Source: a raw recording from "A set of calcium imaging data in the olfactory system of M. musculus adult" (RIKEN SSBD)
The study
In vivo two-photon GCaMP imaging at several levels of the adult mouse olfactory system (sensory neurons, their axon terminals in olfactory bulb glomeruli, mitral/tufted cells), comparing activity during nasal airflow and during odors at several dilutions.

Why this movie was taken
It is one full-field trial of an acetophenone series, dilution 1:100 (inferred from the file name). The mouse is tracheotomized, with artificial sniffing, one cycle per 0.6 s (inferred). GCaMP3 reports calcium in mitral/tufted cells, inferred to be their dendrites in glomeruli. Both panels show the same 509 x 509 µm field, 1.99 µm per pixel. Left: fluorescence in gray, fixed contrast. Right: dF/F against the mean of 48-53 s, blurred 4 µm: black no change, red to yellow to white increase, blue to cyan decrease. The 88 frames are 0.429 s apart (3-frame running mean), covering 39.9 to 77.3 s of an 81 s recording. Stimulus times are not recorded; odor onset at about 55 s is inferred from sampled trials of the series, and the offset is unknown. Single sniffs cannot be resolved and fast flicker may be aliasing. Motion and bleaching are not corrected and detector offset is not subtracted.

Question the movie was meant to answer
Does mitral/tufted cell calcium change around the time of the odor and, if so, where, in which direction and for how long?

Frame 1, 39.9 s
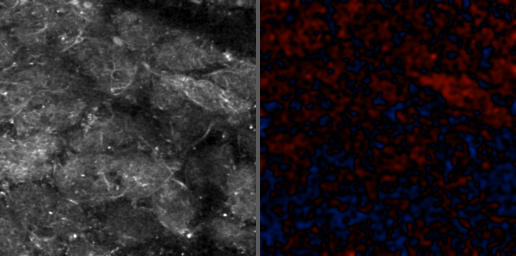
Mitral and tufted cells, the output neurons of the olfactory bulb, fill this field with their apical dendrites. Each rounded patch, roughly 70-130 µm across, is probably one glomerulus packed with fine dendritic branches, and the brighter threads are thicker dendrites. The dark gaps are probably periglomerular tissue and blood vessels. From other work, sensory neurons expressing the same odorant receptor converge on a given glomerulus and release glutamate onto these tufts, while periglomerular and short-axon cells inhibit them and the incoming axon terminals. Odor can therefore raise calcium in some glomeruli and lower it in others. Airflow alone can also drive sensory neurons, partly through mechanosensation (PMC7378796), so the artificial sniffs may keep certain tufts active before any odor. The trial asks how acetophenone changes that ongoing activity.

About 15 s before the inferred odor onset, the dendrites are near their resting state: GCaMP3 fluorescence differs little from the 48-53 s reference, mostly as fine-grained noise. One elongated, fibre-rich glomerulus stands out, about 5% above its reference along much of its length. Its tuft is probably in a phase of spontaneous or airflow-driven activity, though one frame cannot exclude slow drift in focus. The weak field-wide gradient, slightly high on one side and low on the other, follows no glomerular borders and more likely reflects baseline or focal drift, since the dendrites have not shifted sideways.

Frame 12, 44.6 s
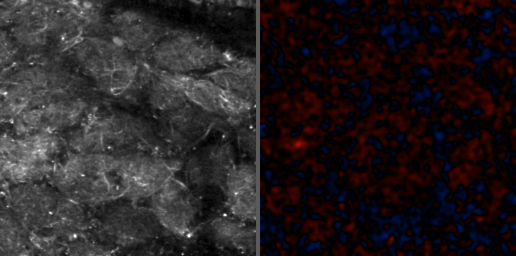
Mitral and tufted tufts keep fluctuating weakly around their resting calcium level, with no sustained, bulb-wide change, as expected before the inferred odor onset. Several glomeruli take part. GCaMP3 in the elongated, fibre-rich glomerulus dips, partly recovers around 41.6 s and again near 42.9 s, then fades. The large lower-central glomerulus, the fibrous one at the field edge and the brightest one rise by about 4-5% near 40.3-40.8 s, and the first two do so again near 42.0 s.

That repeated rise and fall within glomerular outlines argues against slow focal drift alone. The spacing of roughly 1.5 s is what 0.6 s sniffs would give when sampled at this frame rate, so airflow-driven, sniff-locked input is a likely source, although spontaneous activity can add to it.

The dim oval glomerulus bordering the elongated one rises modestly around 41.6-42.5 s and then subsides on its own time course. A small spot at the edge of the brightest glomerulus is raised from about 40.3 s, perhaps a dendritic branch or a slightly shifted bright structure. The earlier field-wide gradient has largely gone, which supports a non-neural origin.

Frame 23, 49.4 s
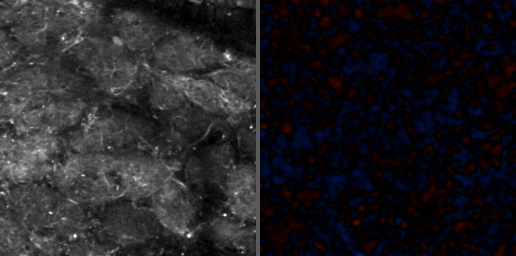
Individual glomeruli still become active separately before the inferred odor onset, then the field settles. GCaMP3 in the elongated, fibre-rich glomerulus rises again from about 45.5 s, is strongest near 46.3 s along almost its whole length, persists to 47.6 s and is back at reference by 48.5 s. Because the rise follows this tuft's outline, shared calcium entry across its mitral and tufted dendrites, from common sensory input or local excitation, is more likely than field-wide drift.

The rounder glomerulus with curved thick dendrites rises briefly at 45.5 s, while a small tuft near the dark edge and one in the opposite corner rise weakly near 46.8 s. The different timing suggests separate input to each glomerulus, though single-frame rises could be aliased sniff responses or noise. The small spot beside the brightest glomerulus fades after 45.5 s, so it was transient.

The quiet from 48.5 s partly reflects the reference window, which has now begun; it does not show that sniff-driven activity stopped.

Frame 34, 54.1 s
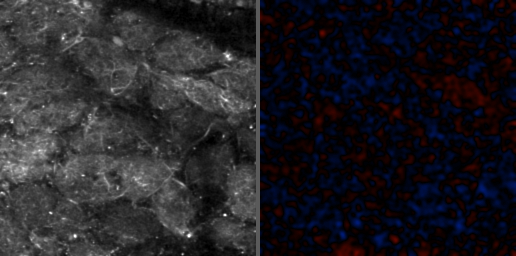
Mitral and tufted tufts are still fluctuating weakly just before the inferred odor onset, with no sustained response. In the elongated, fibre-rich glomerulus, GCaMP3 dips about 4% below its reference mean at 50.2 s, recovers to slightly above it by 51.9-52.4 s, fades near 52.8 s and is modestly raised again at 53.7-54.1 s. The dip need not mean inhibition; it may simply be a pause in ongoing excitation, since the reference averages high and low phases.

The rounder glomerulus with curved thick dendrites also rises at 51.9-52.4 s and returns by 53.2 s. Part of that rise is diffuse across neighbouring tissue, so shared input or a baseline shift could contribute. A small tuft at the field's lower edge brightens weakly at 53.7-54.1 s.

Two rhythms seem to mix here. The dip and recovery last seconds, which suggests slow spontaneous or airflow-modulated activity. The later fade and return are about 1.5 s apart, the period expected when 0.6 s sniffs are aliased. The same faint ripple has run through this tuft, the large lower-central glomerulus, the fibrous one at the field edge and the brightest one, and stays within their borders. Airflow is therefore probably driving this subset sniff by sniff. Any odor effect must exceed these swings or outlast them.

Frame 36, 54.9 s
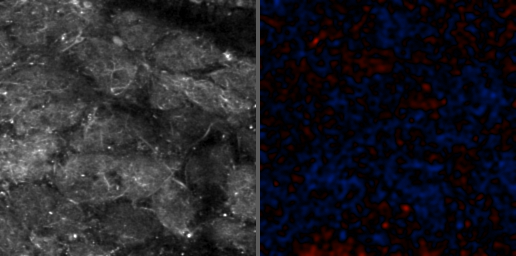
Mitral and tufted dendrites are still fluctuating weakly glomerulus by glomerulus as the inferred odor onset approaches, with no clear odor response yet. The elongated, fibre-rich glomerulus loses its rise by 54.5 s and sits slightly below reference at 54.9 s, in keeping with the airflow-linked ripple it has shown through the baseline.

The tuft cut off by the field's lower edge behaves differently: its GCaMP3 signal stays about 5-6% above reference through all three frames and spreads by 54.9 s. Since the rise began by 53.7-54.1 s, it probably reflects ongoing activity, or a small change of focus at the edge, rather than the start of an odor response.

At 54.9 s, the rounder glomerulus with curved thick dendrites and the lower border of a small tuft beside the elongated one rise faintly, within earlier variation. The weak decrease of 2-4% across central and lower glomeruli crosses their borders, so baseline drift is likelier than inhibition.

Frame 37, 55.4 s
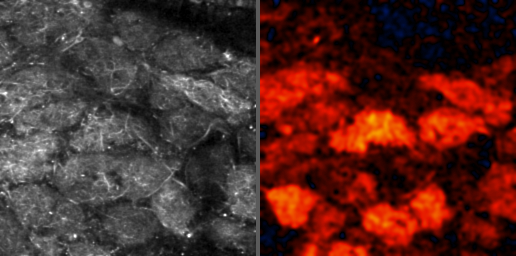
Many mitral and tufted tufts now fire together, the first clear odor-like response, arriving close to the inferred onset. Within one frame, GCaMP3 rises far above the earlier swings, by about 30-40% in the central glomerulus with thread-like dendrites, its neighbour beneath the curved dendrite, and several lower tufts. The elongated, fibre-rich glomerulus joins them at about 20%. Sharp glomerular borders and unshifted dendrites argue against movement. Acetophenone-sensitive sensory neurons are probably releasing glutamate onto these tufts, causing depolarization and calcium entry, perhaps amplified by external tufted cells. Such breadth fits a strong stimulus, since concentrated odors also engage lower-affinity receptors.

Selectivity is harder to judge. The rounder glomerulus with curved thick dendrites stays near reference, but so does almost all tissue toward the dark edge, and the response is stronger farther from it. If the laser scanned from that side, those lines may have been sampled before the odor took effect. The large lower-central glomerulus, well inside the responding part, rises mainly in a patch near its thick dendrites, so some selectivity is genuine. The faint decrease near the dark edge is too noise-like to call inhibition. Frame averaging probably still understates the jump, so these amplitudes are not yet peaks.

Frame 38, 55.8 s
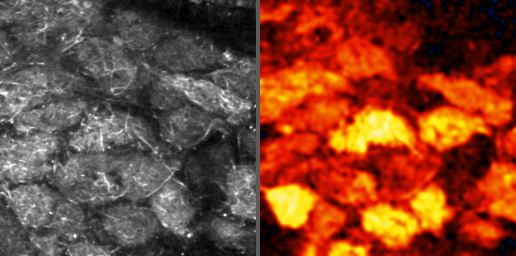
Mitral and tufted tufts toward the dark edge now join the response, while the early responders show a jump already made. GCaMP3 in the central glomerulus with thread-like dendrites goes from about 36% to 76% and the lower tufts climb likewise, in steps as large as the first. Equal steps are what an abrupt rise becomes in a running mean of three frames, so sensory glutamate probably drove these tufts close to their full level within about 0.4 s; the climb need not mean growing drive. A raised strand leaves the central tuft along a thick dendrite, perhaps as spikes carry calcium into it.

The rounder glomerulus with curved thick dendrites now rises across its whole outline, so its quiet at 55.4 s was a delay, not insensitivity. Scan timing explains part of that lag, but the elongated tuft, on nearby scan lines, was already active. A real delay of less than about half a second is therefore likely. In other work, glutamate onto mitral and tufted tufts also starts at different latencies in different glomeruli (PMC8059884).

Selectivity remains: the dim oval glomerulus and the small tuft, both bordering the elongated one, stay within about 10% of reference. Weak signal between glomeruli may be out-of-focus light. The earlier faint decrease has mostly gone, so it gives no support for inhibition.

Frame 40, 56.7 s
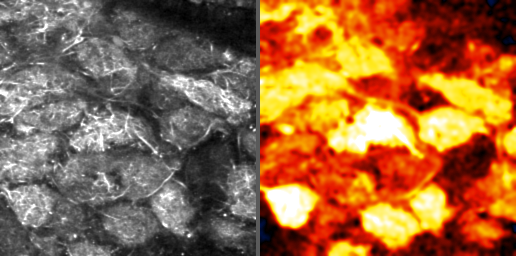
The mitral and tufted response reaches its plateau in most glomeruli. GCaMP3 in the central tuft and the lower corner tuft changes little after 56.2 s and reaches the top of the display, so their true peaks cannot be read. The rounder glomerulus with curved thick dendrites goes on rising to about 85% at 56.7 s, but mostly because a jump that came slightly later is still passing through the frame averaging. Growth looks more genuine in the elongated, fibre-rich glomerulus, the fibrous tufts beyond the rounder one, and a small tuft cut by the field edge near the elongated one, whose signal builds over successive frames. A second sniff adding to the first, or slower sensory input, could do this.

Thick dendrites become clearly raised too: the strand leaving the central tuft, and a thin process arching between it and its neighbour. Spikes probably carry calcium along them.

The large lower-central glomerulus stays moderate, near 35-45%. The small tuft beside the lower corner one falls from about 50% at 56.2 s to 40% at 56.7 s while its neighbours stay high. Its drive may be brief, or periglomerular inhibition may be curbing it. The small tuft beside the elongated one rises only weakly, apart from one spot, so the response is broad but still selective.

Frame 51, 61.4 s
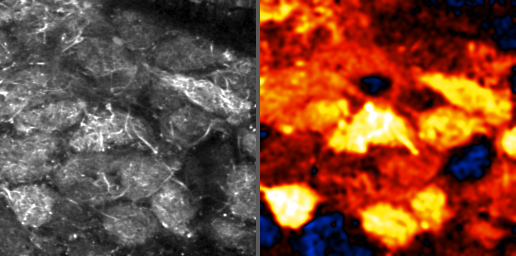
The population response is now sorting into sustained, adapting and suppressed glomeruli. GCaMP3 stays high in the central tuft with its trailing dendrite, the lower corner tuft and the elongated, fibre-rich one. Over nearly 5 s this outlasts the decay expected of GCaMP3, so sensory drive probably continues, although the central tuft has eased from its plateau by 59.7 s. The rounder glomerulus with curved thick dendrites falls to a third of its rise, and a tuft at the field's lower edge sinks from about 90% to slightly below reference, both mostly by 60 s. The fibrous tufts beyond the rounder one fade only partly and stay near 40-60%. Receptor adaptation or growing inhibition could produce either course.

The small tuft beside the lower corner one passes from a rise to below reference, broadly so by 59.7 s, and stays there. A dim, rounded patch on the far side of the field follows a similar course after only a faint initial rise. Both decreases build slowly within bounded patches beside active tufts. Delayed periglomerular or short-axon-cell inhibition could cause this, but so could loss of ongoing sensory drive; in other work, suppressed mitral/tufted calcium was nearly always matched by reduced glutamate input (PMC8059884). In the small area beside the curved dendrites that also falls, a focal shift is harder to exclude.

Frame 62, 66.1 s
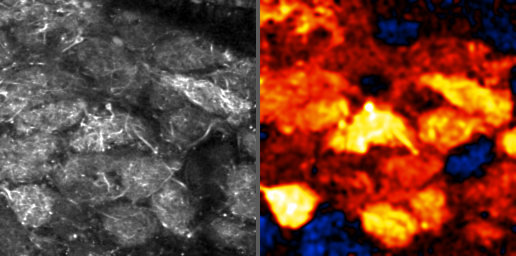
Strong glomeruli are still being driven about 11 s after the response began, while inhibition, or loss of ongoing input, appears to reach another tuft. GCaMP3 in the central tuft eases slowly from its plateau, and the two adjoining lower tufts dim by a fifth to a third, the smaller one more. The elongated, fibre-rich glomerulus and lower corner tuft decline by about a tenth. These unequal rates fit tuft-specific adaptation or inhibition better than uniform bleaching. A faint ripple of about 1.5 s runs through these excited tufts but not the suppressed patches. That is the aliased period of 0.6 s sniffs, so each sniff is probably still delivering odor. The central tuft's trailing dendrite stays raised, as does a stalked knob at its border, perhaps a tufted-cell body or dendrite seen end-on.

The glomerulus against the dark edge, beside the oval one, changes sign: it rose by more than a third at 56.7 s, had nearly lost that rise by 61.4 s, and drops patchily below reference from 62.3 s and more uniformly by 66.1 s. Its bounded shape and excitation-then-suppression course suggest slowly building inhibition or waning sensory drive, though slow focal drift could contribute. The small suppressed area beside the curved dendrites partly recovers from 64.0 s, whereas the tuft beside the lower corner one stays low.

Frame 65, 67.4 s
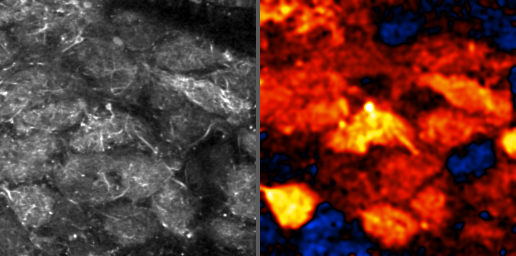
Most excited mitral and tufted tufts now lose calcium almost together, about 12 s after the response began, probably because acetophenone drive is ending. GCaMP3 changes little by 66.6 s, eases by 67.0 s and falls more clearly by 67.4 s in the elongated, fibre-rich glomerulus, the central tuft, its neighbour, the tuft beneath the curved dendrite, the two adjoining lower tufts and the lower corner tuft. This shared timing contrasts with their earlier unequal declines, so odor withdrawal is likelier than tuft-by-tuft adaptation. The drop far exceeds the few-percent sniff ripple, so an aliased sniff trough is unlikely, although a pause in the sniffs themselves would look similar.

The suppressed tufts barely change, and the small low patch above the central tuft partly recovers, which argues against a uniform loss of fluorescence. The stalked knob and the small tuft cut by the field edge near the elongated glomerulus stay high, perhaps because they clear calcium more slowly or remain driven. The brightest glomerulus, weakly raised above the lower corner tuft, falls patchily below reference at 67.4 s; lingering inhibition may outlast its excitation, but one frame cannot establish this.

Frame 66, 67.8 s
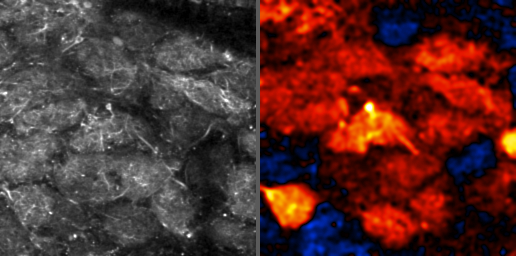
Excited mitral and tufted tufts keep losing calcium together, so a second consecutive falling frame strengthens the case that acetophenone drive is ending, although the odor offset is not recorded and a pause in sniffing remains possible. GCaMP3 drops further in the central tuft and its trailing dendrite, the elongated, fibre-rich glomerulus, the tuft beneath the curved dendrite, the adjoining lower tufts and the lower corner tuft, which had been the most persistent. Their remaining signal probably combines slow calcium clearance, indicator decay and frame averaging with residual input.

The glomerulus above the lower corner tuft is now below reference across most of its area, making the patchy fall at 67.4 s more credible as inhibition outlasting excitation, or lost airflow-driven activity. The suppressed tuft by the dark edge also stays low.

Against this decline, the oval glomerulus between that tuft and the elongated one rises across its outline, and the rounder one with curved thick dendrites rises weakly. Release from inhibition or returning airflow-driven activity could explain this, but one frame cannot separate an off-response from ordinary fluctuation.

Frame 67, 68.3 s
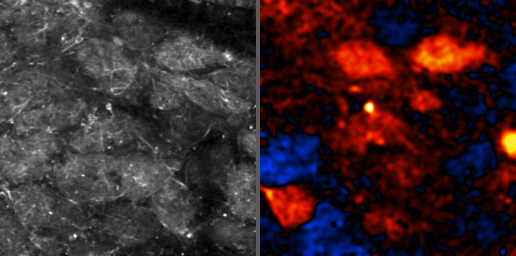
Acetophenone drive has very probably ended, and a separate set of mitral and tufted tufts is becoming active as the odor-excited ones go quiet. GCaMP3 falls steeply for a third frame in the central tuft and its trailing dendrite, the adjoining lower tufts and the lower corner tuft; the elongated, fibre-rich glomerulus is back near reference. Such a sustained fall makes a sniff-linked dip less likely.

Against it, the oval glomerulus and the rounder one with curved thick dendrites rise further, filling their outlines, and the small tuft beside the elongated one, largely unresponsive to odor, joins them. This strengthens the case for an off-response: perhaps rebound after inhibition, or airflow-driven input returning, though frame averaging makes consecutive frames overlap.

The glomerulus above the lower corner tuft sinks further below reference across its outline, while the patch beyond the curved dendrite partly recovers. Suppression therefore does not lift everywhere together. The stalked knob stays high while its stalk fades, suggesting slower calcium clearance there.

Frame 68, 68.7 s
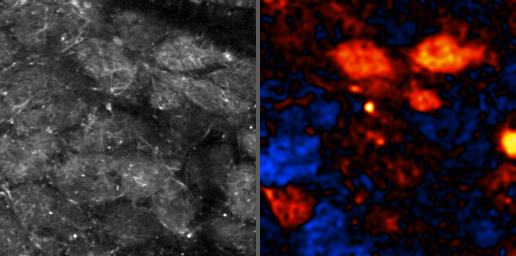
Acetophenone-driven activity has nearly cleared from the central mitral and tufted tuft, while the off-active set keeps its calcium. GCaMP3 there falls to a faint remnant, with a few small spots lingering, perhaps thicker dendrites or cell bodies that clear calcium more slowly. The lower corner tuft eases more slowly, so some residual input may continue there. The stalked knob also begins to shrink.

The small tuft beside the elongated glomerulus rises further and the rounder one slightly, while the oval one holds. This frame shares no raw images with 67.4 s, so frame averaging alone cannot explain their rise, although returning airflow-driven activity remains as plausible as rebound.

The tuft by the dark edge returns close to reference and the dim far-side patch partly recovers, which fits release from inhibition. Conversely, tissue above the strongly suppressed glomerulus newly dips, including one rounded tuft that had been excited by about 60% until the shared fall, and the tuft beneath the curved dendrite slips about 4% under reference too. An after-suppression in strongly driven tufts, from adaptation, inhibition or lost airflow drive, could explain this, but with one weak frame drift remains possible.

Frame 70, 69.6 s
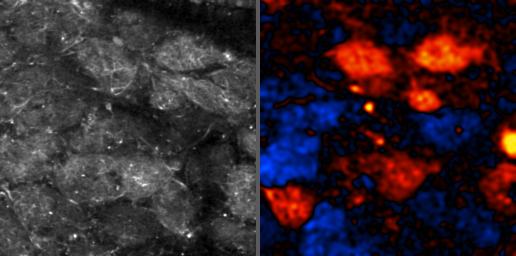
The off-period activity is spreading, while tufts the odor had driven sink below reference. GCaMP3 rises through 69.1 and 69.6 s in one half of the large lower-central glomerulus, to about 13%; the other half stays near reference. This half had held a larger rise, about 30%, during the odor and lost it only at the shared fall, so its activity returns rather than appears for the first time. The fibrous glomerulus below the small edge tuft, also odor-excited, regains a weaker signal. Returning airflow-driven input or release from inhibition could produce both. The rounder and oval glomeruli stay raised, the oval one easing slightly.

The lower corner tuft has stopped falling, so its signal now looks maintained by ongoing input rather than just slow calcium clearance.

The dip above the strongly suppressed glomerulus deepens and broadens, making noise less likely, and the tuft beneath the curved dendrite, strongly excited until 66.6 s, now lies about 8% below reference. Adapted sensory neurons, spike-driven inhibition or lost airflow drive could leave such an undershoot. The equally excited central tuft settles at reference instead, which argues against uniform drift. Its spots and the stalked knob linger, the knob still fading.

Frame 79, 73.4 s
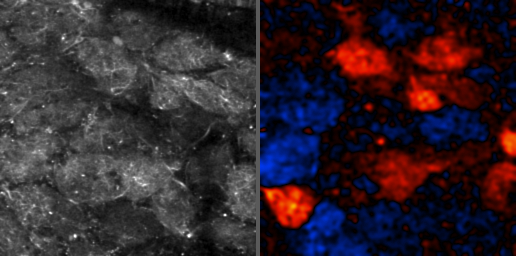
Mitral and tufted tufts are now in a slow post-odor phase, in which off-period activity shifts between glomeruli while suppression persists. GCaMP3 in the oval glomerulus declines steadily, yet the small tuft beside the elongated one strengthens until about 72 s and eases only later, and the rounder one mostly holds. The elongated, fibre-rich glomerulus rises weakly again from about 70.0 s, to 11% at 70.4 s, then subsides. The active half of the large lower-central one is highest near 70.9 s and has a smaller peak near 72.6 s, a spacing that fits aliased sniffs. Such unequal courses fit separate inputs: sniff-linked airflow drive in these last two, and a smoother rebound or tonic drive in the oval tuft.

The lower corner tuft brightens slightly and stays high, supporting continued drive rather than slow clearance. By contrast, the stalked knob loses most of its signal within 2-3 s, as lingering calcium might. The small edge tuft needs about 4 s to halve, much longer than the central tuft took with the same indicator, so dwindling input is likelier there.

The glomerulus above the lower corner tuft and the tuft beneath the curved dendrite stay low, suggesting lasting inhibition or reduced drive. The two adjoining lower tufts also slip about 5% below reference. The tuft by the dark edge dips again, so its earlier recovery was not lasting release.

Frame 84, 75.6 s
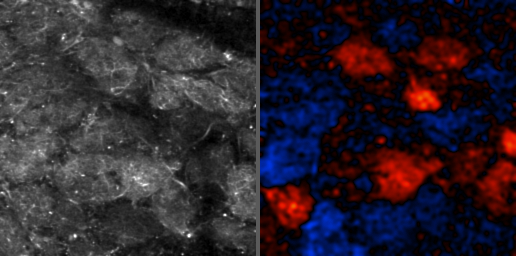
Mitral and tufted tufts are still changing independently in the post-odor phase, with some losing their off-period activity while others keep a rhythmic one. GCaMP3 in the rounder and oval glomeruli declines, and the elongated, fibre-rich one returns close to reference. The small tuft beside it dips slightly near 74.3 s, then recovers, with its tapering process still raised, probably a dendrite sharing the tuft's calcium.

The active half of the large lower-central glomerulus stays raised but ripples, with peaks near 73.9 and 75.6 s and a dip between, and the fibrous glomerulus below the small edge tuft follows the same course more weakly. A spacing of about 1.5 s is that of aliased sniffs, so airflow is probably driving both; this fits renewed sniff-linked input better than a single decaying rebound. The dim patch beyond the curved dendrite, suppressed during the odor, is now weakly above reference, most clearly at 75.2-75.6 s.

The lower corner tuft loses nearly half of its remaining rise, so its drive may be waning. Suppression lightens slightly in the glomerulus above it and in the tuft beneath the curved dendrite, as slow loss of inhibition or returning drive might produce, but persists beside the corner tuft.

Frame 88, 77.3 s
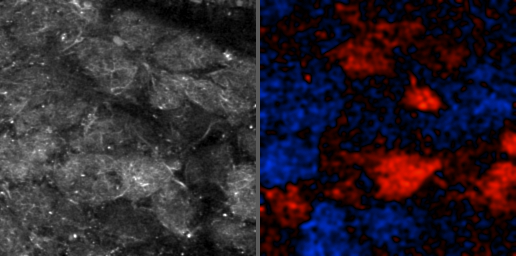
Mitral and tufted tufts end the recorded sequence still reshuffling their activity, about 9-10 s after the inferred end of acetophenone drive, rather than settling back to the pre-odor baseline. GCaMP3 in the active half of the large lower-central glomerulus and the fibrous one below the small edge tuft dips at 76.0-76.4 s, then rises in both by 77.3 s. Their parallel course continues the ripple of about 1.5 s, so they probably share sniff-locked, airflow-driven input. The oval and rounder glomeruli have shown almost no such ripple since the odor, so their slow fading looks more like a decaying rebound or tonic input.

The lower corner tuft holds until 76.4 s, then loses about another third of its small remaining rise, so its prolonged drive is probably failing. The tuft by the dark edge climbs from below reference to weakly above it, perhaps released from inhibition. The elongated, fibre-rich glomerulus sinks about 5% below reference, mostly at 77.3 s, as it did before odor; a trough in its rhythmic input or a slight focal shift could explain this.

The small tuft beside it stays active, and suppression persists around the corner tuft, so some changes outlast the odor response by many seconds.

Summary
Sensory neurons excite mitral and tufted dendrites within glomeruli, while periglomerular and short-axon cells inhibit these tufts and their inputs, as known from other work. GCaMP3 reports the resulting dendritic calcium. From 39.9 to 54.9 s, individual glomeruli fluctuated weakly. A faint ripple of about 1.5 s, the alias of 0.6 s sniffs, was confined mainly to the elongated, large lower-central, edge-fibrous and brightest glomeruli, which are probably driven by airflow. At 55.4 s many tufts rose together, most of them nearly to plateau within about one scan frame; the climb to 56.2-56.7 s is largely frame averaging. Excitation then diverged: the central, elongated and lower corner tufts stayed high, others faded by 58-60 s, and several fell below reference, through inhibition or lost drive.

From 67.0 s most excited tufts declined together, suggesting odor offset, and the central one was nearly quiet by 68.7 s. The oval and rounder glomeruli rose from 67.8 s and the small tuft beside the elongated one from 68.3 s. The glomerulus above the lower corner tuft sank, and some strongly excited tufts undershot reference. To 77.3 s activity kept shifting between glomeruli and some suppression remained.

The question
Yes. Calcium rises abruptly and glomerulus by glomerulus at 55.4 s, far beyond earlier swings (compare 54.9 s), and stays high in the strongest tufts for about 12 s (66.1 s), until the shared fall from 67.0 s. Bounded decreases develop more slowly, from about 58-60 s, and some outlast excitation (68.7, 77.3 s). Another set rises as excitation ends. Two further trials at the same inferred dilution repeat the onset, the fall and the same excited, suppressed and off-active glomeruli, so direction, place and duration are reproducible. Attribution to acetophenone still lacks stimulus times and a blank trial. Peak size, single sniffs and latencies below about 0.4 s cannot be read, partly because scan lines are sampled at different moments, and inhibition cannot be separated from lost excitation.

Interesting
1. The off-active set differs from the strongest odor responders. The small tuft beside the elongated glomerulus rose only weakly during odor (under 20%), yet reached about 38% near 72 s and stayed raised to the end. The oval one, also weak during odor, reached about 40% and carried almost no sniff ripple, so rebound or tonic input fits it better than returning airflow drive. The rises repeat in three trials; their cause is uncertain. Test: repeat odor offset with airflow stopped, and with inhibitory receptors blocked.

2. The brightest resting glomerulus, above the lower corner tuft, was raised during odor (about 45% at first, later 15%) but lay some 10-14% below reference from 68.3 s to the end. Its sniff ripple was also less than half its pre-odor size, in all three trials. It may have lost airflow-driven input, through adaptation or inhibition of its terminals; I am moderately confident. Test: record its sensory terminals alongside mitral/tufted calcium, and compare with no-odor trials.

3. From 69.1 s only one half of the large lower-central "glomerulus" became active again, with a fairly sharp border, and the two halves also kept different odor plateaus. At roughly 240 µm long it is probably two glomeruli; the median effective diameter in adult mice is about 78 µm (PMC12686850). Test: image in depth with a periglomerular nuclear label, and compare odor tuning.

